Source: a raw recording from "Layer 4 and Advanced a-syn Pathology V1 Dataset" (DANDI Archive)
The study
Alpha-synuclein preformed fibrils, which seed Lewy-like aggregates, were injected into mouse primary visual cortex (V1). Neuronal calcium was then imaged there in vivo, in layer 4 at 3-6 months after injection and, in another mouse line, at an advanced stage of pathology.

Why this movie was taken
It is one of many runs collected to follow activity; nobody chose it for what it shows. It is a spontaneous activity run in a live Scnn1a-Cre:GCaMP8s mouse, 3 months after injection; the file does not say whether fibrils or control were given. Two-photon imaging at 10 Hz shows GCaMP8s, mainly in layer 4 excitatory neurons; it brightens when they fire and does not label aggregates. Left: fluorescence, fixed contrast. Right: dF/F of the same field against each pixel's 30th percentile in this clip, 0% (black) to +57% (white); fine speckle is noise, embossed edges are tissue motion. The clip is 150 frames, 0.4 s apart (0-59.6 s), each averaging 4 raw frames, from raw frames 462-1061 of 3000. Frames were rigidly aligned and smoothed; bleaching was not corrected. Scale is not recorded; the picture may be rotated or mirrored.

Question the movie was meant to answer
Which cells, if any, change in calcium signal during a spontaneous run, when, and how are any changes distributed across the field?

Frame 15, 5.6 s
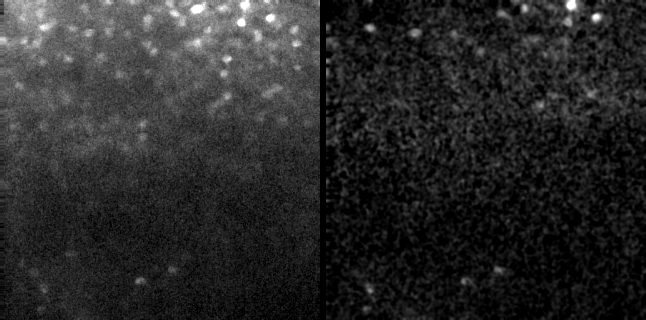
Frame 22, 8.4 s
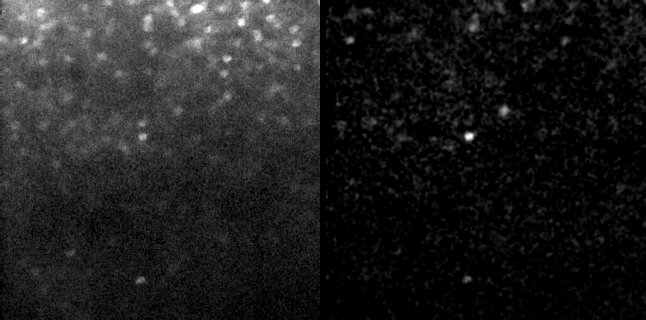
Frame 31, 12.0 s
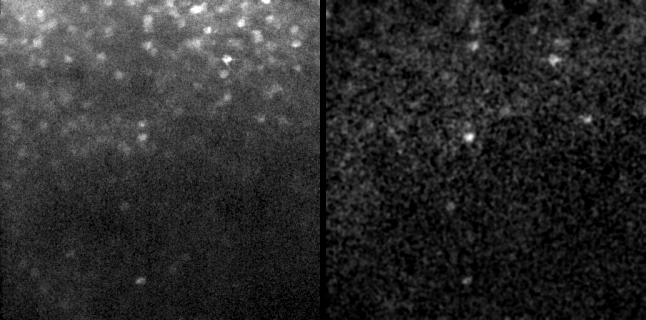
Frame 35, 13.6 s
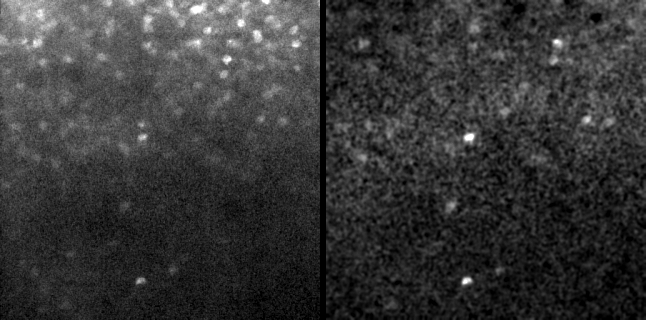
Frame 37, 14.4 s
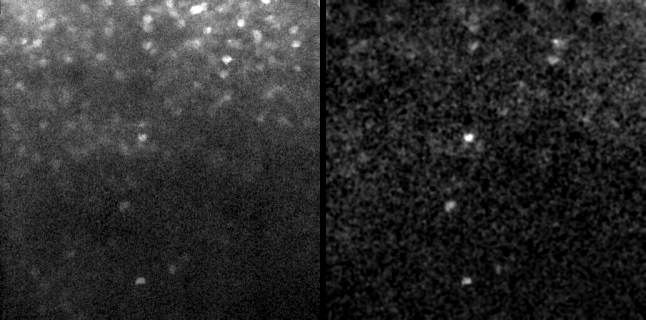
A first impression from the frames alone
Active set changes in three concerted turnovers (near 6, 29 and 41.6 s) separated by lasting patterns. Notes and frames: about 25-32 of 84 measured somata change direction within a couple of seconds at each turnover, with rises and falls mixed, more than independent timing would give. Between turnovers the same cells stay recognisable for 10-20 s. Inference: the layer 4 network may hold metastable patterns that are reset by cortical state or shared input. Main rival: a small depth step that swaps which somata are sampled. Several cells fade over 1-2 s or more, which favours firing but does not exclude slow drift in depth.

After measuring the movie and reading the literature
Active cell set swaps when the brain jerks
In a one-minute recording of spontaneous activity in mouse visual cortex, the set of active layer 4 cells changes abruptly three times, and all three swaps fall in or right beside a brief sideways shift of the tissue that suggests the animal moved; what links movement to the swap, and whether a small focus slip contributes, is untested.

The cause of these swaps could not be tested: there is no depth stack and no running, pupil or eye record. What can be seen is this.

The first reader saw the active layer 4 population change hands three times, and the pixels agree. Across 97 somata, moment-to-moment similarity forms blocks with edges near 6, 29 and 41.6 s. Shifting each trace independently rarely gives changes as large as the first two; the third is secure with ranked or globally corrected traces but not with every normalisation, and each of the first two fails one or more variants. Changes are mixed: 28, 22 and 18 cells of 97, the last not above chance by count. Two patterns last 10-20 s; the one after 29 s mostly fades in about 4 s. The opening pattern partly returns later.

The reader could not see what accompanies the turnovers, because the clip had been aligned. From the borders left by alignment I rebuilt tissue movement: jumps of up to 3 px at 4.4-6.8, 29.2-31.6 and 39.2-41.2 s. All 3 named turnovers sit in or beside a jump. Over six movies 13 of 16 significant turnovers do, against 6.8 expected; this is clear in this mouse (10 of 11) but not in the other two (3 of 5, p=0.34). Comparing only still moments before and after, 11 of 16 bouts left a larger change than equal still gaps. In the main movie 2 of 4 did, and the 29 s bout did not.

A slip of focus remains the serious rival. Cell-masked texture shifts slightly at the first turnover and partly returns, and changed cells alter a little in shape. Against it, the changes are isolated cell bodies of both signs, the strongest changers fluctuate in still tissue, and during the first and largest displacement the earlier pattern persisted. Few-micron slips matter less for larger structures (PMC7318612). I put firing tied to movement at about 65%.

Self-generated states are not needed for most events, though 3 of 16 occurred in still tissue. Movement-linked modulation of layer 4 is known (PMC5030095), as are opposite-sign locomotion cells in V1 (PMC8376248). What remains is the form: a mixed-sign swap that outlasts the bout and can partly return. Gaze shifts could explain this but are untested, and saccade responses are scarcer in V1 layer 4 (PMC10506534). Nothing here bears on alpha-synuclein, because treatment is not recorded.

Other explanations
1. Lasting depth step after a bout (about 25% as main cause; a minor share is plausible). For: turnovers lie beside tissue motion; the rest-to-rest test cannot separate a lasting focus slip from firing; cell-masked texture differs between 0-4 s and 8-18 s (0.93, against 0.99 within 8-28 s) and partly returns (0.96); patch shapes of changed cells at 6 s are less alike (median 0.94 against 0.98, 10th percentile 0.79 against 0.945). Against: the firing evidence above; PMC7318612 states that larger structures change relatively little with few-micron z motion. Texture could also change because dendrites and defocused cells fire.
2. Intrinsic metastable states with no trigger (about 10%). For: 3 of 16 significant peaks in still tissue (37.2 s in rec_16238800, 45.6 s in rec_16239209, 46.8 s in rec_16239153; the last touches a short 44.4 s bout); bouts without a clear swap. Against: 13 of 16 near motion; cells come and go within the long pattern.
3. Chance overlap of slow independent traces: rejected for 6 and 28.8 s in most normalisations, weaker for 41.6 s.
4. Processing. Frame averaging (0.4 s) cannot create mixed-sign plateaus of 10-20 s. The clip is 600 of 3000 frames, so rates and dwell times are not general. The dF/F panel was not used. Alignment hid the motion rather than making the swaps; rest-to-rest comparison excludes in-bout errors only. A single plane cannot exclude depth. Brightness, bleaching and saturation are unlikely (mixed signs; global subtraction keeps all three; 2 ROIs saturated).
5. Fibril pathology: untestable, injection not stated.

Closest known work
Nearest opened: PMC5030095 (passages): two-photon imaging in V1 layers 2/3 and 4; layer 4 locomotion modulation is like layer 2/3, and excitatory cells are largely unresponsive in darkness. Same: movement-linked changes in layer 4 cells. Differs: running was measured there; the passages read do not describe a synchronous swap of a lasting active set. What is left as new is only that description: a mixed-sign swap at a bout, outlasting it, with partial return of an earlier pattern.
PMC8376248 (passages opened): V1 layer 2/3 ensembles in spontaneous activity, cells positively and negatively correlated with locomotion. Differs: layer, stability across days.
PMC10506534 (passages opened): saccade-enhanced, suppressed and direction-selective cells, including under gray screen. Saccade-responsive rates are lower in V1 layer 4, which counts against a plain saccade response. Differs: responses to saccades, not long plateaus.
PMC9534749 (abstract only): V1 combines visual and pulvinar input at saccades.
PMC8643497 (passages opened): fibril-seeded mice, somatosensory layer 2/3, more spontaneous and whisking-linked activity and synchrony. Differs in area, layer, seeding site and measure.
PMC7318612 (passages opened): z motion in running mice creates apparent activity, mainly in boutons.
PMC8900181, PMC9732829 (abstracts only): metastable cortical states; the latter under anaesthesia.

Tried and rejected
Frame splices: no repeated-frame or jump signature. Saturation: 2 of 97 ROIs. Residual subpixel shifts alone mislead because integer shifts were already removed; motion was rebuilt from replicated border pixels. Static-texture depth test with lateral controls (0.5 px 0.96, 1 px 0.94, 2 px 0.84): its sensitivity to a few microns of depth could not be calibrated. Neuropil brightness shows no step matching all three events. Some falling cells (197,42; 214,30) dropped before the 6 s bout. The 29 s bout did not exceed still gaps in the rest-to-rest test (12%), consistent with its brief pattern. Motion thresholds (1 px) and windows were set by me; peaks are not fully independent. In rec_16239150 one long bout had no still reference. A check printed nothing (script error). Raw frames beyond the clip were not available; the last search was refused.

